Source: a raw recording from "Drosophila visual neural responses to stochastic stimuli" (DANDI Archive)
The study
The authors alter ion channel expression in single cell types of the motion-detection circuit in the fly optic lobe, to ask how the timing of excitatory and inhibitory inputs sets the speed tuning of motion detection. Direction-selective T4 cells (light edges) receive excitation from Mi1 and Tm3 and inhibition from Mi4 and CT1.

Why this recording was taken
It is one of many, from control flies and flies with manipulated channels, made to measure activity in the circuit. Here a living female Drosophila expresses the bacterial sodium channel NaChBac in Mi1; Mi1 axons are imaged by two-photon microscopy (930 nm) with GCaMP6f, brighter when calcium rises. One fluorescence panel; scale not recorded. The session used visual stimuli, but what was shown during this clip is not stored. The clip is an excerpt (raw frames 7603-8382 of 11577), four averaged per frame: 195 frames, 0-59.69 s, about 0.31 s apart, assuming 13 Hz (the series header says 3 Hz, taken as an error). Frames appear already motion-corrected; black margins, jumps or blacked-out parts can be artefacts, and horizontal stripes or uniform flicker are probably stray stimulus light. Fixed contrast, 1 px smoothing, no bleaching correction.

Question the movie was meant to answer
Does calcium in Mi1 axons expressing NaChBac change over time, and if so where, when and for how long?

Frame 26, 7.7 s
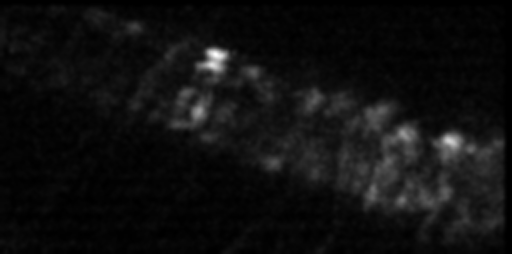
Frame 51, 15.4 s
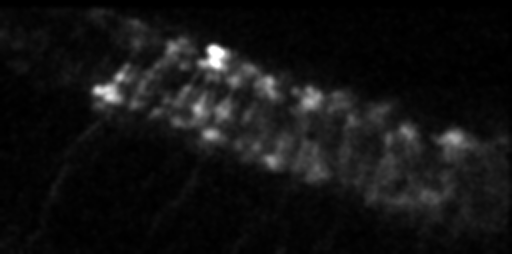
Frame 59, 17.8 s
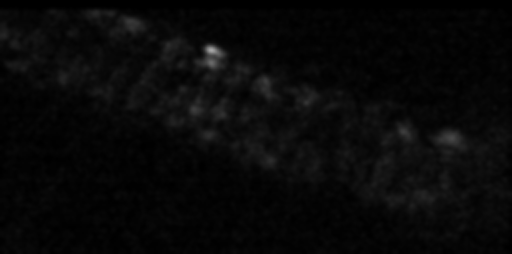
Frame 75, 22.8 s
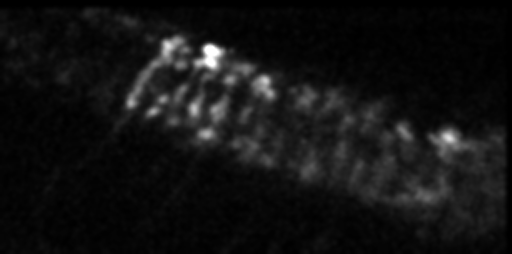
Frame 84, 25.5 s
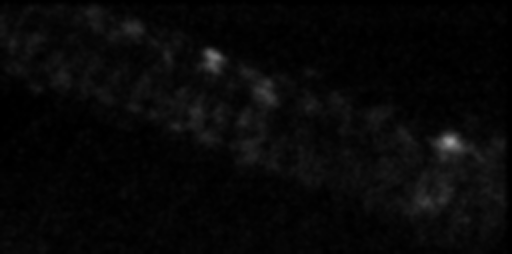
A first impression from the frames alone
The margin cell fires large, brief, intermittent events and skips cycles in which its neighbours respond. Seen: it is strongly lit near 4.6, 15.4, 43.4, 52.9 and 56.0 s and more weakly near 32.3-32.6 s, but is dark at 22.8, 25.8 and 35.7 s when the adjacent curved-neurite cell is bright. The event times fall loosely at two phases of the 10 s cycle (about 3 s and 5-6 s), with failures at both. It goes from dark to bright in one 0.3 s step. Inference: a cell near threshold that sometimes makes a regenerative NaChBac event would behave like this. So would a cell with a receptive field at the edge of the display or a stimulus that is not identical each cycle. Mi1 normally signals in a graded way (established), so an all-or-none amplitude distribution would be notable.

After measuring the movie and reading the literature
Edge neuron fires rare, isolated calcium bursts
In one fly carrying an added sodium channel, one visual neuron at the edge of the responding area stayed silent for most of a minute and gave six sharp calcium events with almost nothing in between, while its neighbour flickered about 31 times; whether the added channel causes this cannot be decided from these movies.

Mi1 is a columnar medulla neuron, established to signal in a graded way. In this fly it also carries the bacterial sodium channel NaChBac. The tests that would decide the cause could not be run: there is no stimulus log, the one control movie is too dim and unsteady, and only four-frame averages are available. What follows concerns one cell and six events.

The observation holds. The margin structure gives six events in 60 s at every threshold tried. In 109 quiet frames the residual never exceeds 0.016, against 0.152 for the smallest event. Its curved neighbour makes 31 peaks of many sizes, most without a margin response. Events fill the lobe, the neurite above and faintly the axon, as one cell would. Movement, saturation and the jump frames do not explain them. Three details of the first reading were wrong: the 32.6 s event is large and the 56.0 s event weak, two of six events rise in a single frame, and the phases form one broad window.

The interpretation is unsettled. The empty gap suggests a threshold. Passing four neighbours' traces through an indicator-like power law or a simple threshold did not reproduce it, which leaves room for a regenerative step, but this cell's own drive is unknown. Against such a step, integrals vary 3.5-fold, which averaging cannot cause; decay is like that of other cells; none of two other NaChBac flies shows it; and neighbours of the same genotype are graded. The smallest event followed the shortest interval, but five intervals are not significant (p 0.09), and events also tend to shrink with time.

All 43 sparse image blocks, about three structures, lie on the left flank beside nearly unresponsive tissue; four usable other movies have none. Those flies responded in synchronous blocks, so they may have seen another stimulus. Activity level is raised at events in seven of ten neighbouring ROIs, uncorrected, but its rise is locked to onset in only two. All six events fall in active windows of another fly's recording, yet 18% of circular shifts do as well, so that is weak.

I therefore favour, at about 50%, an edge column with weak drive and a threshold of unspecified origin, with NaChBac regeneration at about 30% and a rarely lit receptive field at about 18%.

The nearest opened paper reports NaChBac potentials in fly Kenyon cells (PMC12487611). What is left as new is a description of one cell. The source paper could not be opened, and searches found no report of it.

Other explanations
1) Regenerative NaChBac potentials in a cell near threshold, about 30% (can coexist with weak drive). For: genotype; 0 intermediate responses in 109 quiet frames; whole neurite and axon involved; a power or simple threshold transform of neighbours does not reproduce the gap; NaChBac potentials of >100 ms occur in 5 of 7 fly Kenyon cells and 0 of 7 controls. Interval-size relation fits recovery from inactivation but is not significant (rho 0.82, p 0.09, n=5). Against: sizes are not all-or-none (integrals 0.84, 0.94, 0.94, 0.79, 0.67, 0.27), and averaging does not explain that; events mostly shrink with time, so run-down fits too; decay is not longer than in neighbours; 0 of 2 other NaChBac flies show it; neighbours with the same genotype in this fly have graded amplitudes; no usable control. 
2) Local stimulus that lights this patch only six times, with a graded response, about 18%. For: graded sizes; needs no special cell property. Against: adjacent columns have tens of responses. Not testable without the log. 
3) Movement or focus artefact, under 2%: 1 of 6 events coincides with a shift over 1.6 px.

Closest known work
PMC12487611 (passages opened), the nearest: NaChBac in Drosophila Kenyon cells gives >100 ms transient 'NaChBac potentials' in 5 of 7 cells and 0 of 7 controls, with reduced odour-evoked GCaMP6f responses. Same: channel, fly neurons, cell-to-cell differences. Different: spiking olfactory cells, current injection, no visual input, no distribution of single-cell calcium events. Left as new: a description of one Mi1 cell with six isolated calcium events and an empty amplitude gap; no mechanism. 
PMC8891015 (passages opened): whole-cell Mi1 voltage under binary white noise, positively correlated with luminance. Same cell type; no NaChBac, voltage rather than calcium, no sparse events in the passages read. 
PMC9884108 (listing only): nonspiking fly interneurons with local activity; different cells, no added channel.

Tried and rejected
Two-phase clustering: rejected. Strict all-or-none size: rejected, 3.5-fold spread in integral that averaging cannot make. Longer decay from a NaChBac plateau: not seen. Visual locking through another fly's active windows: downgraded, circular-shift p 0.18 and 9 of 11 over all sparse events; windows of the other three movies capture 0, 0 and 1 of 6. Indicator supralinearity acting on neighbour-like drive: does not reproduce the gap. Sparse-block excess as a product of jump frames: rejected, 43 of 388 remain after removing them, against 49 of 393 before. Motion, saturation, jump frames: rejected. Control comparison: impossible.

